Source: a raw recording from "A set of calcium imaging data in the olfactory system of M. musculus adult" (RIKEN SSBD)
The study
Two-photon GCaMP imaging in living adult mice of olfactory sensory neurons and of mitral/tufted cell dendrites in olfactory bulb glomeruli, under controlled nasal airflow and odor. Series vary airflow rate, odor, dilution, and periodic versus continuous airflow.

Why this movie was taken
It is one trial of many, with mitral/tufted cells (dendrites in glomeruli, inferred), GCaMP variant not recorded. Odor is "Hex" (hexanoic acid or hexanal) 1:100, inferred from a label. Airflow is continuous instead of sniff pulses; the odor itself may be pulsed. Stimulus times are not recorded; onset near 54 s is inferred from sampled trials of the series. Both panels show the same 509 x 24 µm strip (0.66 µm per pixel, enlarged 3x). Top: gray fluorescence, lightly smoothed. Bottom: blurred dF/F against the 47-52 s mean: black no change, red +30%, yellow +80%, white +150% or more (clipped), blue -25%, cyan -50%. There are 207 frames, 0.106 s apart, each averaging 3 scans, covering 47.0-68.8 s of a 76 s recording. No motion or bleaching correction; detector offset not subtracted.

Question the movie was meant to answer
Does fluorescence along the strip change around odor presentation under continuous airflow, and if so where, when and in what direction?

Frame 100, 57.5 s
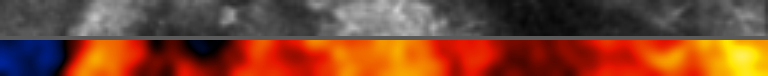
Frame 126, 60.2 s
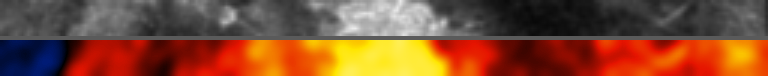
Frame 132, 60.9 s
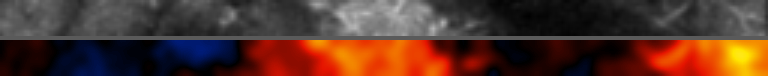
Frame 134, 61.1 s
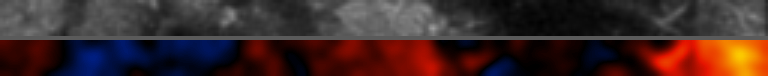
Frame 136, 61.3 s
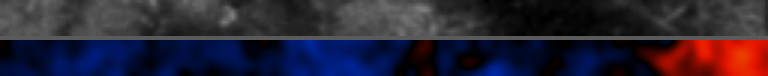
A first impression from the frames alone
A small neuropil domain is excited, then suppressed through the odor, and raised afterwards, opposite in sign to its neighbours. Frames: this domain is raised with the first burst (54.7 s) and is back near baseline by 55.0-55.7 s. It lies below baseline from about 56.3 through 60.9 s, while tissue on both sides and directly next to it stays excited. From about 65 s the same spot is repeatedly above baseline (65.0, 66.0, 66.9, 67.5, 68.2 s). The notes mention only its dip at 60.9 s and later rise. Scattered light from its neighbours would raise it, so the true suppression may be deeper. Inference: it is probably the edge of another glomerulus under feedforward or lateral inhibition, with rebound. A slow focus change remains possible.

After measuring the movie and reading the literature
Sustained suppression was mostly a frame-sampling illusion
A small patch of olfactory bulb that seemed switched off during the odor was really pulsing upward about every 0.6 s with brief shallow dips between pulses, and the still frames that were picked fell almost always on those dips.

What could not be tested comes first: no structural channel, pharmacology, odor-free trial or second animal was available, so the cause of any dip is unknown. All counts concern one patch in two trials.

The first reader saw a patch of neuropil excited by the first odor burst, held below baseline through the odor, and raised afterwards. The frames quoted do show this. At full rate the patch is not held down. It pulses about every 0.6 s, and 12 of 41 frames from 56.2 to 60.45 s are below zero, against 8 of 9 of the stills. Sampling every sixth frame turns the same trace into suppression or excitation according to the starting frame alone. The cycle mean is positive in 9 of 9 cycles in each trial. The excitation is weak after the third cycle: in the main movie only 3 of 9 cycles exceed the largest pre-odor cycle.

Part of the first reading survives. The patch is a domain of its own: its raw pulse amplitude is more than twice that of the tissue below and the dark gap, in both trials, though the bright profile beside it is stronger and may add light. Between pulses it dips slightly below baseline (7 of 7 trough-phase frames in each trial); a test on per-cycle minima did not show this in the main movie. After the last pulse it falls below baseline for under a second (z -3.5 and -5.8) while the large patch and right-hand tissue are still raised. In the second trial the dark gap dips too. During the pulses the patch is in phase with the large patch and adjacent tissue (r 0.84-0.94), not opposite.

The late rise is not established here (z 0.9; 23 of 36 frames positive, against 7 of 8 stills) and is clearer in the other trial (z 2.8). It covaries with the far-left tissue, so shared state or focus could contribute. Lateral motion is too small to matter.

Sustained inhibition hidden by neighbour light is not excluded: subtraction can make the mean negative, but its sign depends on the factor. Feedforward or lateral inhibition is an untested inference, and one study of glutamate input found little evidence for it.

The nearest paper opened, PMC6597857, already reports inhalation-locked fluorescence with occasional suppression in mitral/tufted cells. Little is left as new. The likely source paper could not be read. The practical lesson for these two trials is to read them at full frame rate, since stills near 0.6 s apart alias the rhythm.

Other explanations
1. Sustained inhibition hidden under scattered light. For: subtracting the tissue below at k 0.5 gives -0.026 (main; +0.013 Hex_16), and larger factors or brighter references go further negative. Against: with the dark gap the mean stays >=0 up to k 0.7 (+0.008, +0.063) and is -0.019 at k 1 in the main movie. The right factor is unknown. About 15%.
2. Pulses are only bleed-through. For: in-phase correlation 0.84-0.94; after odor in Hex_16 the patch still correlates 0.82 with tissue below and 0.77 with the far-left tissue. Against: local amplitude peak in both trials, above the tissue nearest to it on two sides; the bright profile on the third side is stronger (0.077 vs 0.047), so part may spread from it. About 7%.
3. Lateral motion or duplicated frames: too small or absent. Slow axial focus change: cannot make 0.6 s pulses; not excluded for the marginal late rise, which covaries with the far-left tissue (r 0.52). About 25% for the late rise.
4. Feedforward or lateral inhibition with rebound: fits the off-dip and inter-pulse dips; rebound is not established in this trial (z 0.9). Untested. About 35% for the dips only.

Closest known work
Nearest: PMC6597857 (opened, passages). Artificial inhalation with two-photon GCaMP6f in mitral/tufted cells; inhalation-linked suppression present but rare (8 of 93 mitral, 5 of 240 superficial tufted cell-odor pairs), said to be commoner at 2 Hz. Same: cycle-locked fluorescence with dips. Differs: averaged and cell-level at 0.25 Hz; here single trials, one neuropil patch, net excitation.
PMC8059884 (opened, passages): glutamate on M/T dendrites; pure suppression 54 of 748 and biphasic 26 of 748 glomerulus-odor pairs; M/T suppression nearly always accompanied by reduced glutamate, little evidence for lateral or feedforward inhibition. Bears against that mechanism.
PMC8578712 (opened, passages): suppressed and excited M/T tufts together; suppression eliminated by APV+NBQX.
PMC11908152 (opened, passages): excited and suppressed M/T glomeruli in awake mice.
PMC7378796 (opened, passages): sniff-locking in GCaMP6f; cites Iwata 2017.
PMC3610170 (opened, passages): general context only.
Left as new: nothing beyond another example, in 1 patch, of a biphasic cycle-locked response.

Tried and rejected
Integer phase correlation failed on an API error; replaced by a least-squares shift estimator that recovered an imposed displacement. Surround subtraction with four references and four factors: sign depends on the choice, so not used as evidence. Antiphase with neighbours: rejected for the large patch and adjacent tissue; the smaller left patch is out of step (r -0.16; its peaks lag the large patch by about 200 ms). Withdrawn from my first draft: that the dips are no deeper than noise (the phase-matched test in a check shows them), and that the post-odor pulses of Hex_16 alone prove own activity (they correlate with adjacent tissue; the amplitude map is the better evidence).

Could processing have produced it? Choosing stills (excerpting) produced the sustained look. Averaging 3 scans per frame does not alias a 0.6 s rhythm sampled at 0.106 s. The 4 um blur mixes neighbours, but the gray panel, only lightly smoothed, agrees. The unsubtracted offset scales dF/F and not its sign; gray and colour amplitudes differ for that reason.

